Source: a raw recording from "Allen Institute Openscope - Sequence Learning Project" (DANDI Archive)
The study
Head-fixed mice on a running wheel passively watch three 2 s natural movie clips (A, B, C) while two-photon microscopy images four visual cortical areas at two depths each. Random-order sessions come before and after training sessions with the fixed order A-B-C. The study asks whether cortical neurons come to predict a learned sequence, and whether this is common to several areas.

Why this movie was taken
It is one of many recordings, not chosen for what it shows. It is a training session (repeats 285-295 of 500; one earlier training session) in awake female mouse 677038, 103 days old, Cux2-CreERT2;Camk2a-tTA;Ai93(GCaMP6f), 29 min into the session. Area: posteromedial visual cortex (PM), 275 µm deep. GCaMP6f in upper-layer excitatory neurons brightens when a cell fires. Left: fluorescence, fixed contrast. Right: dF/F against each pixel's median in this clip, 0% (black) to +31% (white), more smoothed. Flickering speckle is noise. 142 frames, 0-59.26 s, about 0.42 s apart, each averaging 4 raw frames; 1.21 µm per pixel; motion-corrected by the authors. Clips run back to back: A from 0.8 s, B from 2.8 s, C from 4.8 s, repeating every 6 s. Recorded running speed (3 s means) is 25-79 cm/s, generally higher in the second half. Steadily active cells may look dark on the right.

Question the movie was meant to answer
Which cells, if any, change brightness, when, and is there any relation to the clips or running?

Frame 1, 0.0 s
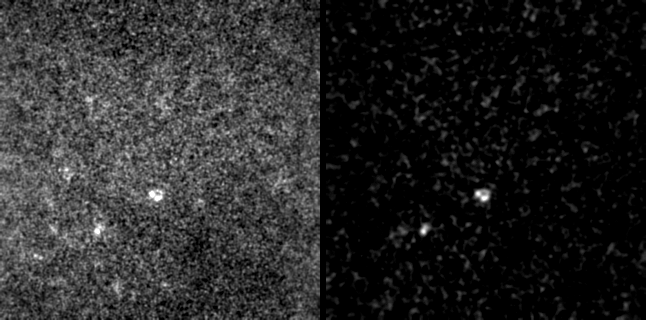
PM is a higher visual area that receives input from primary visual cortex. At 275 µm the imaging plane cuts through upper-layer excitatory neurons, whose recurrent local connections and long-range inputs combine visual drive with signals about running and arousal. When one of these cells spikes, calcium enters through voltage-gated channels and binds GCaMP6f, so its soma brightens within a fraction of a second and fades over roughly a second or less, longer after a burst. In other mouse visual recordings, upper-layer firing is sparse, with few cells active at any instant. The repeating A-B-C order lets us ask whether any cell fires at a consistent point in the sequence, or instead follows locomotion or its own irregular bursts.

At this moment, about 1.2 s into clip C, the population is mostly quiet. One neuron near the centre is strongly active, its calcium signal forming a ring around a darker middle, as expected for GCaMP largely excluded from the nucleus. A second, smaller source nearby is also above its median, with a faint patch beside it that may be neuropil or noise. A few other spots are bright in raw fluorescence but barely raised in dF/F, so they probably sit near their usual level. One frame cannot tell whether clip C drove the two active sources.

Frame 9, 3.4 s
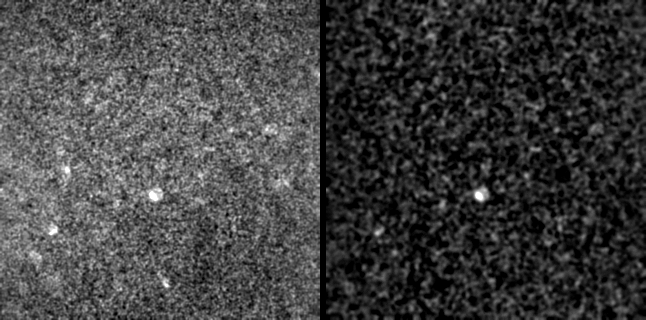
The central neuron is firing in separate bursts rather than staying on. Its calcium signal falls by about half by 0.4 s, is gone by 1.3 s, surges again at 1.7 s midway through clip A, sags through 2.5 s, and is strong again by 2.9 s, just after B begins, then partly declines by 3.4 s. GCaMP6f clears quickly enough for each rise to mean fresh spikes. Activity in C, A and B argues against simple preference for one clip, though it could still follow particular scenes. The second source seen at the start also fires again at 0.8 s, as A begins.

Other neurons take brief turns during A: one at the lower left and one near the right edge are active at 1.3 s, with a weaker cell on the left, and one at the upper right peaks near 1.7 s. An upper-left source rises modestly then too. This is sparse, staggered firing, and only repeats can show whether A drives it. The faint patch noted earlier becomes ring-like at 0.4 s, so it is probably a weakly active soma. The field-wide lift at 3.4 s is about as large in dim tissue as in bright tissue, which suits stray screen light better than active neuropil.

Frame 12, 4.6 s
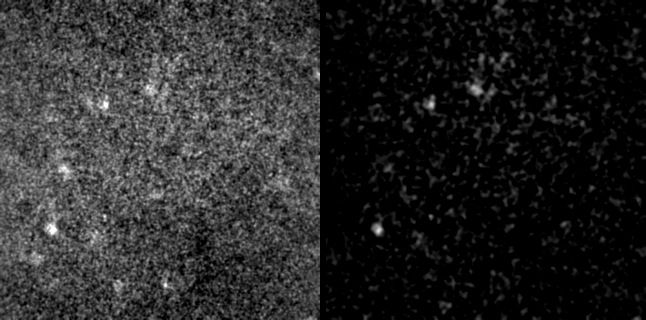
The active set turns over late in clip B. The central neuron falls from strong activity at 3.4 s to near its median by 3.8 s and stays low, so it probably stopped bursting. That drop is fast even for GCaMP6f, and steady somata also lose a little contrast at 3.8 s, so a small focus shift may exaggerate it. The field-wide lift fades over the same moments.

After a quiet stretch, three sources rise at 4.6 s, about 1.8 s into B. A lower-left neuron, only weakly raised until now, becomes clearly active, and a compact source appears in the upper left, where one rose in mid-A at 1.7 s. A broader one in the upper middle, with faint patches around it, could be a soma with active neuropil or several out-of-focus cells. Because the background is falling, these rises are local, probably new spiking. They may share visual drive from late B, or anticipation of C, but one pass cannot separate these from chance or running.

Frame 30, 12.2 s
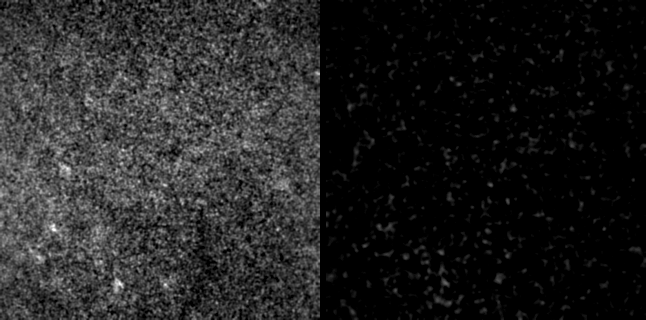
The lower-left neuron goes from modest activity to a strong burst that lasts through clip C: it is by far the brightest cell at 5.9 s, mid-C, and fades only into A, by 8.0 s. It is silent late in A, then fires again from the A-to-B change at 8.8-9.2 s, stays active through B, and is near its median by 12.2 s, 1.4 s into C. Both bursts span the B-to-C change, but they begin about 2 s apart in the sequence, so any link to it is loose in timing. The upper-middle source also returns right at that change, at 10.9 s, now compact, so it is probably a soma.

The upper-left source fires strongly through mid and late A, from 7.6 to 9.2 s, where it had also risen modestly on the first pass; its activity late in B shows that A is not its only trigger. A left-side neuron and a weaker cell nearer the centre join it at 8.4 s, and the central neuron returns briefly at 7.6 s. The right-edge cell is active at 7.1 s, early in A, as on the first pass. At 12.2 s no cell stands out, and steady somata keep their usual contrast, so the population is quiet rather than out of focus.

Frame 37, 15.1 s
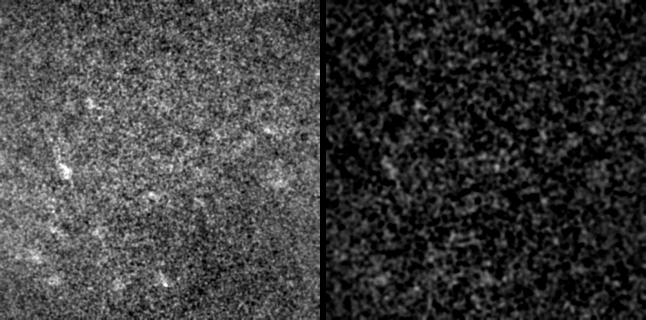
A small set of neurons takes brief, staggered turns around the C-to-A change, and then the population goes quiet again. A left-side neuron rises weakly at 12.6 s, late in C. At 13.0 s, 0.2 s into A, a compact source just above it is strongest and another near the right edge is also active. Both are fading by 13.4 s, when an upper-right neuron takes over, and all are near their medians by 14.3 s. Such short transients probably reflect a few spikes each.

The repeats now say something about drive. The right-edge cell has been active within 0.5 s of A's start on all three passes, and the compact left source and the upper-right cell also return to early A from the first pass, at the same places. An early-A scene, or the change itself, probably drives this small group, with strength varying from pass to pass.

A lower-middle neuron rises modestly at 14.7 s, as A ends. The field-wide lifts at 13.0 and 15.1 s follow clip changes and are of similar size in dim and bright tissue, which favours stray screen light over neuropil. The 15.1 s lift therefore does not show that many cells fired.

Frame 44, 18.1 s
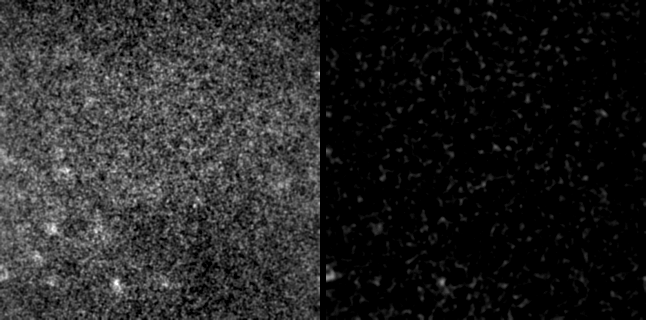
Around the third B-to-C change one earlier neuron keeps its timing and another does not. The compact upper-middle source is active at 16.8 s, just as C begins, and fading by 17.2 s; it has now fired near this change on all three passes. C's images cannot have started it so early, so a late-B scene or anticipation of C remain the candidates, and the fixed order cannot separate them.

The lower-left neuron that burst around the two earlier changes is silent until a weak rise at 17.7-18.1 s, about 1 s into C. The cell active at 16.0-17.2 s, strongest at 16.8 s, is a different one, lying about 60 µm below it. The two earlier partners are therefore not tied to each other, and the lower-left neuron's link to the sequence is weaker than the upper-middle cell's.

Late in C, at 18.1 s, a source at the left edge and a lower neuron rise modestly against a very low background, so their signals are local.

Field-wide lifts at 15.1-15.6 s and 17.2 s again follow clip changes and are similar in dim and bright tissue, which favours screen light over running.

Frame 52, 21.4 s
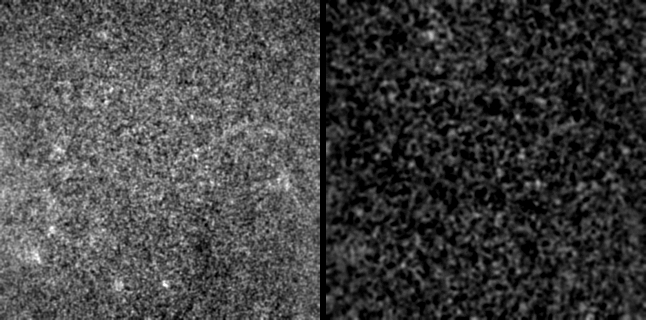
A lower neuron fires the strongest burst of this stretch. Weakly raised at 18.1 s, it is intensely active by 18.5 s, still within C, with short extensions and patches beside it that are probably its own dendrites filling with calcium. The patches are gone by 19.3 s, while the soma stays strong until 19.8 s and is faint by 20.2 s, well into A, so the later glow may be partly indicator decay after a large burst. A left-side neuron rises weakly beside this burst at 18.5-18.9 s, across the C-to-A change, where it was also weakly active on the previous pass.

The right-edge cell is weakly active at 19.3 s, 0.5 s into A, its fourth pass in a row. Two others fire later in A: the upper-left source at 19.8-20.2 s and a lower-left cell at 20.2 s, different from those seen before. The upper-left source has been active in mid-A on three of four passes, so an A scene may drive it unreliably. As B starts at 21.0 s both have faded, and a different cell near the top rises weakly, as it did early in B before.

The field-wide lift at 21.4 s again follows a clip change. A thin curved structure, probably a neuronal process, appears with it, but steady somata keep their contrast, so a focus shift is unlikely to explain the lift.

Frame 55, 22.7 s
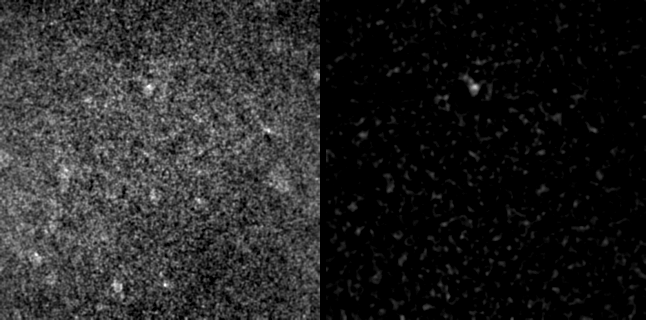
The upper-middle neuron fires again at the B-to-C change, giving it activity near that point on a fourth pass. It is near its median at 22.3 s and clearly active at 22.7 s, about 0.1 s before C starts, so C's images are unlikely to have triggered it. A late-B scene or anticipation of C remain the candidates. The background is falling as it rises, so the spiking is local; a short extension beside the soma may be its dendrite. The lower-left neuron shows no rise by 22.7 s, again separating the two.

Earlier in B, the top cell fades by 22.3 s. A short elongated source at the upper right is brightest at 22.3 s and nearly gone by 22.7 s. It lies where the upper-right neuron fired early in A on earlier passes, so this is probably that neuron or its process, now active late in B, which means A's images are not its only drive.

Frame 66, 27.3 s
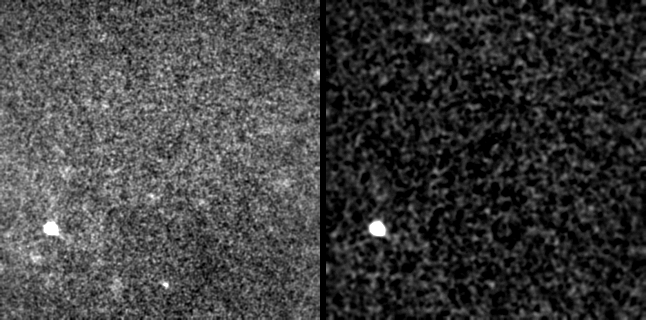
The lower-left neuron fires two separate bursts on this pass. It rises at 23.1 s and is strongest at 24.0 s, 1.2 s into C, so its earlier absence at 22.7 s meant a late response, not a missed one. Its calcium fades by 24.4 s and is near median at 25.2 s, so the signal that is intense from 26.9 s reflects new spikes. That burst begins within 0.1 s of B's start, much as one did early in B on the second pass, so a late-B scene or anticipation of C cannot explain all its firing.

Late in C, a left-edge source rises from 24.0 s and a lower neuron from 24.4 s. They are the pair seen at 18.1 s, so shared drive by a C scene becomes plausible. The second source of the opening moments is also weakly raised at 24.0 s, again 1.2 s into C. In A, the upper-left source rises at 25.6 s, is strongest at 26.1-26.5 s, and is fading by 26.9 s. It has now been clearly active in mid-to-late A on three passes, which strengthens a link to A. The upper-right neuron joins at 26.1 s, again in A.

Field-wide lifts at 23.5 and 27.3 s again follow clip changes and are equal in dim and bright tissue, as stray screen light would be.

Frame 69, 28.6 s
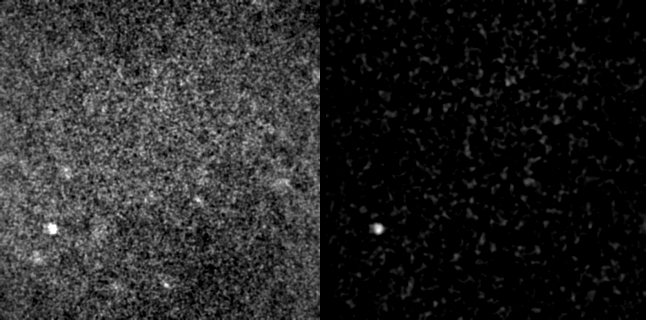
The lower-left neuron's early-B burst is winding down, and no other cell clearly joins it. Its calcium signal stays at the top of the display range through 28.2 s, though its bright area shrinks slightly, then drops to a moderate level by 28.6 s, 1.8 s into B. GCaMP6f clears fast enough that more than a second of strong signal probably means a large burst or continued spiking, but the clipped range hides which. On the first two passes and the fourth this cell was rising or strong around the B-to-C change; here it is fading just before C. Its link to the sequence therefore looks loose in timing, and anticipation of C is a poor account of this burst.

The upper-middle neuron shows no clear rise by 28.6 s, but C starts only at 28.8 s, so a late response remains possible. The field-wide lift persists to 28.2 s, then falls within one frame. The neuron's own drop remains after the surrounding signal is subtracted, and steady somata keep their contrast, so it reflects falling calcium rather than the lift or a focus shift.

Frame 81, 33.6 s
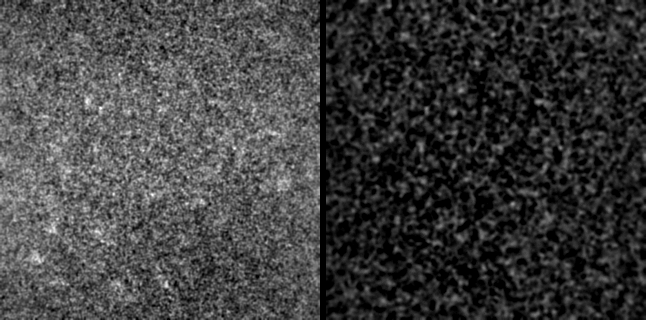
The lower-left neuron's long burst ends in C, but not smoothly. Its calcium falls by 29.4 s, 0.6 s into C, rebounds at 29.8 s, and is near median by 30.7 s, so it fired again briefly. A neighbour about 55 µm away is strongly active at that same moment, 1.0 s into C, and fading at 30.3 s. It is the second source of the opening moments, which was also active 1.2 s into C then and, weakly, at 24.0 s, so a C scene probably drives it unreliably. The upper-middle neuron shows no rise around this change.

At 30.7 s, 0.1 s before A, a cell right of centre and the left-side neuron become active together. The left-side neuron has now fired near the C-to-A change three times, and such early timing points to late C or the change itself. In A, the upper-right neuron rises at 31.1 s, peaks at 31.5 s and is almost gone by 31.9 s. It has been active in A on most passes, so A probably drives it, unreliably. The upper-left source gives no clear response.

The field-wide lift is present soon after all three clip changes (29.4, 31.1 and 33.6 s) and low late in the clips, a timing that favours screen light over running. No neuron stands out from 32.4 to 33.6 s.

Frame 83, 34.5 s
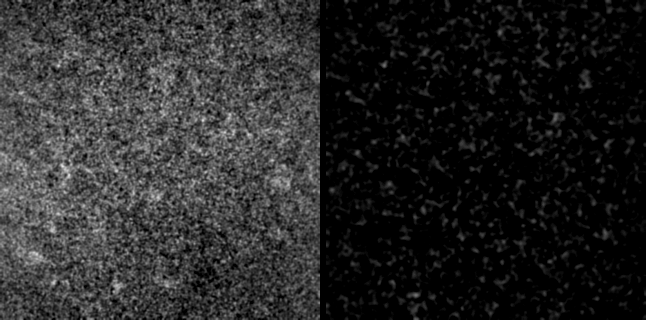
The population stays quiet through late B, with no neuron firing clearly enough to stand out from the noise. Neither the lower-left neuron nor the upper-middle neuron has risen by 34.5 s, 1.7 s into B and 0.3 s before C. On two earlier passes the lower-left cell was already active during B, so this silence again shows that any drive from B, or anticipation of C, is unreliable or variable in timing. A response after C begins is still possible. Several somata remain visible in raw fluorescence without a dF/F rise, so they probably sit near their usual calcium level rather than firing a new burst.

The field-wide lift weakens only slightly by 34.0 s, then mostly disappears by 34.5 s. Steady somata keep their contrast through this drop, so it hides no activity by defocus; falling late in the clip again fits screen light.

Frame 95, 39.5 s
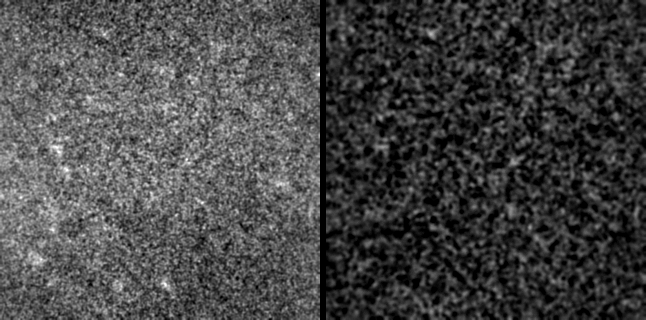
A few neurons fire briefly and in turn, one at the B-to-C change and more around C-to-A. The upper-middle neuron rises at 34.9 s, 0.1 s into C, with fine extensions that may be its dendrites, and is near its median by 35.7 s. This is its fifth response at this point in six passes, too early for C's images to have started it. The lower-left neuron shows no rise.

At 36.6 s, 0.2 s before A, the left-side neuron rises modestly and the cell right of centre begins to. The latter is strongly active at 37.0 s, with a short tapering extension that is probably a proximal dendrite filling with calcium, and is near its median by 37.8 s. Both were active just before A on the previous pass too, so a late-C scene or the approaching change is a better candidate than A's first images.

By 37.8 s, 1 s into A, another left-side cell is clearly active, and a lower-left cell peaks at 38.2 s, the same one that fired 1.4 s into A at 20.2 s. Both fade by 38.7 s, when the upper-left source again shows no late-A response. The second left-side cell and the top cell rise weakly early in B, at 39.1-39.5 s.

The field-wide lift is again present early in C, A and B (35.3, 37.0, 39.5 s) and weakest late in A; it is as large in dim as in bright tissue, as screen light would be.

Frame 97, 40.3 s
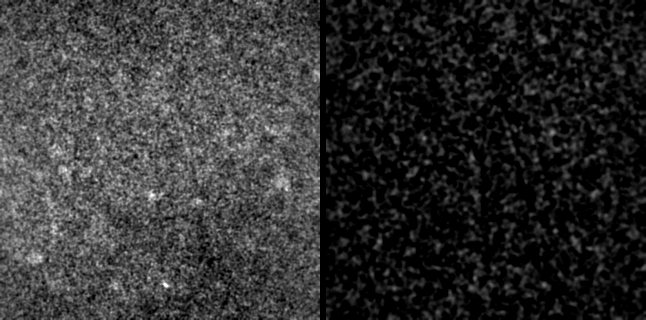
The population stays quiet through most of clip B, and no neuron rises clearly above the noise by 40.3 s, 1.5 s into B and 0.5 s before C. The lower-left neuron was already active by this point in B on two earlier passes but shows no burst here, again suggesting that its drive is unreliable or shifts in time. The upper-middle neuron is also near its median, though it has usually risen closer to the change, so a response could still come. A few small spots, including one in the lower part of the field, stay bright in raw fluorescence without a matching dF/F rise, so they probably reflect steady calcium or baseline indicator rather than new spiking.

The field-wide lift weakens slightly at 39.9 s and largely disappears by 40.3 s. Its fall at a similar point in B on the previous pass supports a clip-locked source, and its even size across tissue makes screen light likelier than neuropil.

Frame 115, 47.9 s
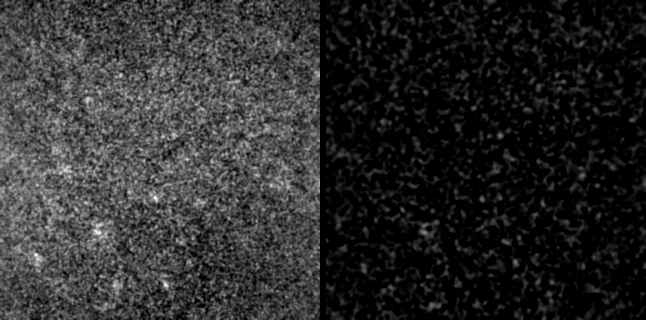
A lower neuron breaks the quiet with one strong burst at the C-to-A change. It is already rising at 42.4 s, 1.6 s into C, and intensely active at 42.9 s, so spiking began in late C rather than in response to A's images. It is the lower neuron active late in C at 18.1-18.5 and 24.4 s, so this third pass strengthens drive by a late-C scene or by the approaching change, with skipped passes between. By 44.1 s its calcium is approaching its median, as expected after a brief burst. The left-side neuron is weakly raised at the same change.

Another left-side cell then rises modestly at 45.0-45.4 s, soon after B begins, as it did on the previous pass, and is gone by 46.7 s. A weak ring-like rise at 47.9 s, 1.1 s into C, belongs to the neighbour of the lower-left neuron, which was also active 1.0-1.2 s into C at 0.0, 24.0 and 29.8 s. This fourth pass makes a C scene its probable drive. Neither the upper-middle nor the lower-left neuron fires near the B-to-C changes.

The field-wide lift is again strong early in B (45.4 s) and absent late in B (46.7 s). The mouse generally runs faster in this half, yet few cells fire, so running does not visibly recruit this population.

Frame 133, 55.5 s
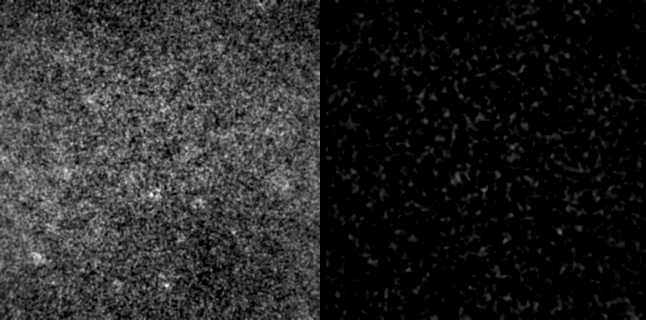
The left-side neuron fires one of its strongest bursts just as C gives way to A, and the population is then mostly quiet for a full pass. The burst appears within one frame at 48.8 s, falls by 49.2 s, and lingers weakly to 49.6 s. This neuron has now been active within 0.3 s of the C-to-A change on six passes, several times before A began, so a late-C scene or the approaching change is its probable drive. The cell right of centre is weakly raised beside it, as at two earlier C-to-A changes.

The upper-left source then rises modestly at 49.6-50.0 s, in mid-A, its first response there since 26 s. The neighbour of the lower-left neuron shows another weak rise at 53.8 s, 1.0 s into C, the fifth pass with activity at that point. Neither cell of the former B-to-C pair fires near 53 s, and the lower neuron stays silent at the next C-to-A change. A few lower somata stay bright in raw fluorescence without a dF/F rise, consistent with steady calcium or baseline indicator.

The field-wide signal still follows the clips: modest early in A, lowest at 50.4 s late in A, strongest at 51.7 s in B, then falling through C. It rises as much in dim as in bright tissue while almost no soma fires, which suits screen light.

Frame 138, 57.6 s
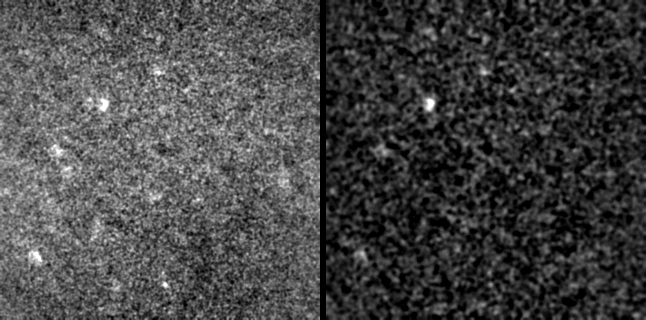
The population leaves its quiet spell with three neurons firing in turn across the A-to-B change. A lower-left cell brightens at 55.9 s, 1.1 s into A, against a still-low background, so it is firing locally; it fades by 56.7 s, as expected after a few spikes. Lower-left cells were also active mid-A near 20.2 and 37.8 s. If this is the same cell, an A scene may drive it unreliably.

A left-side neuron shows a faint rise at 56.7 s, just before B, is strong at 57.2 s and modest at 57.6 s, so late A or the change itself could have started it. An upper-left neuron then becomes intensely active within one frame at 57.6 s, 0.8 s into B. If it is the source seen earlier in mid-to-late A, this timing further loosens its link to A.

The field-wide lift returns early in B, as on earlier passes, and may inflate weaker rises, including a small upper-middle spot. The strong somatic signals far exceed it and probably reflect new spikes.

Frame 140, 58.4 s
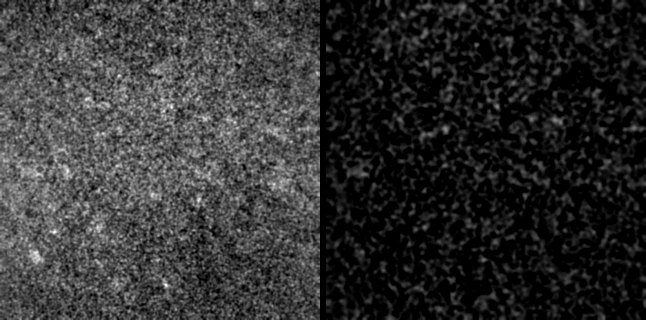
The three-cell sequence ends quickly, and one more neuron takes a brief turn before the population goes quiet late in B. The upper-left neuron collapses from intense activity at 57.6 s to a faint spot at 58.0 s, and the left-side neuron is also near its median by then, so both probably stopped firing after short bursts.

The upper-middle spot grows at 58.0 s while the background lift weakens, so it is probably real, local spiking. It is not the earlier B-to-C neuron but a separate cell about 24 µm away, weakly active once before at the same stage of B, 0.9 s in, at 9.7 s. A B scene may drive it, though two events are weak evidence. It is gone by 58.4 s.

By 58.4 s the background has fallen late in B, as on earlier passes. Steady somata keep their usual contrast against their surroundings, so the silence is not explained by a focus shift.

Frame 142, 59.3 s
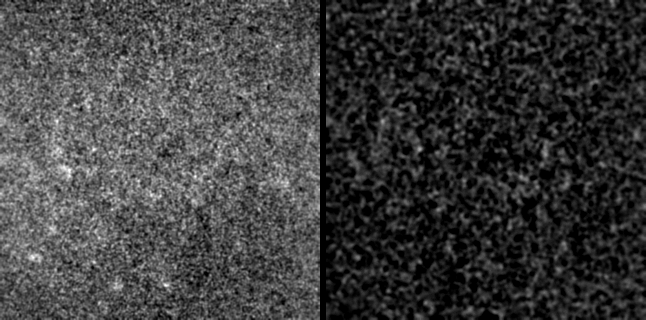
The population stays quiet as clip B gives way to C, and no soma rises clearly above the noise by 59.3 s, 0.5 s into C. Neither the lower-left nor the upper-middle B-to-C neuron fires, so both skip this change as they have skipped every one since 34.9 s. A later lower-left response, like the one that peaked 1.2 s into C at 24.0 s, would fall after the recording ends.

The field-wide signal reaches its low at 58.8 s, as C starts, then lifts by 59.3 s, again following a clip change without somatic firing. Steady somata stay distinct through that low, so focus does not explain it; screen light remains the likeliest source.

Over the minute, a few neurons fired sparse, brief bursts. Several returned to the same point of the A-B-C cycle but skipped many passes, and none was visibly recruited by running. Fixed order cannot separate scene drive from prediction.

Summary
Upper-layer excitatory neurons in PM combine visual drive with internal and locomotor signals. Spikes admit calcium, and GCaMP6f reports this as brief somatic brightening. Over about ten passes of A-B-C, firing was sparse: one or a few cells burst in turn, usually for a second or so, against a mostly quiet population. Several cells kept a place in the cycle. An upper-middle neuron fired at the B-to-C change on five of the first six passes (4.6, 10.9, 16.8, 22.7, 34.9 s). A left-side neuron fired near C-to-A on six passes (12.6, 18.5, 30.7, 36.6, 42.9 weakly, 48.8 s). A right-edge cell fired early in A on the first four passes, an upper-left one in mid-to-late A on five, and a lower neuron late in C on three (18.5, 24.4, 42.4-42.9 s). Others were loose: a central neuron burst mainly from 0 to 3.4 s, and a lower-left neuron fired long bursts at 4.6-7.6, 8.8-11.8, 23.1-24.4 and 26.9-29.8 s, starting at different points of B and C. The first half was busier than the second.

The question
The movie answers this largely for which cells and when, and partly for the clips. About twenty sources changed clearly. Thirteen of 21 returned to one part of the cycle more than when each pass was shifted independently (P below 0.01), against 2 of 150 spots without active cells; some rest on only a few events. So there is a relation to the clips, but an unreliable one, with cells skipping many passes. In other mouse recordings most visual thalamic and cortical neurons, including those in AM-PM, fire in particular movie segments (PMC10619982), which fits scene drive; fixed order cannot separate that from prediction. Running recruited no visible population increase: active moments fell from 145 to 55 between halves while speed rose, but speed is confounded with time. Weak responses could be lost in noise.

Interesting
1. Two neurons fired around B-to-C early on but were not a pair. The upper-middle cell kept its timing and fired before or just as C began; the lower-left cell drifted, and at 16.0-17.2 s a different cell about 60 µm away fired instead. The upper-middle cell then skipped its last four changes. This could be adaptation, a state change with faster running, or chance. I am fairly sure of the timing, unsure of the cause. Test it by extracting both cells across all 500 repeats, and by asking in random-order sessions whether late B alone drives the upper-middle cell.

2. The field-wide signal is probably mostly screen light. The 6 s cycle explains 88% of its variance, it rises by nearly the same amount in dim and bright tissue, and it does not follow running speed (r = 0.03). The same clips give nearly the same course in this mouse on two other days, including a random-order session standing still, where it stays flat on average through grey screens. I am fairly sure, but some neuropil signal could be hidden within it. Test it by imaging with the laser off.

3. The source active at 0.0 s, which neighbours the lower-left neuron, was active 1.0-1.2 s into C on five passes (0.0, 24.0, 29.8, 47.9, 53.8 s), three of them weakly, and once as A began. One C scene probably drives it unreliably. My confidence is moderate. Test it by averaging its trace over all C presentations, including random-order sessions, against shuffled times.

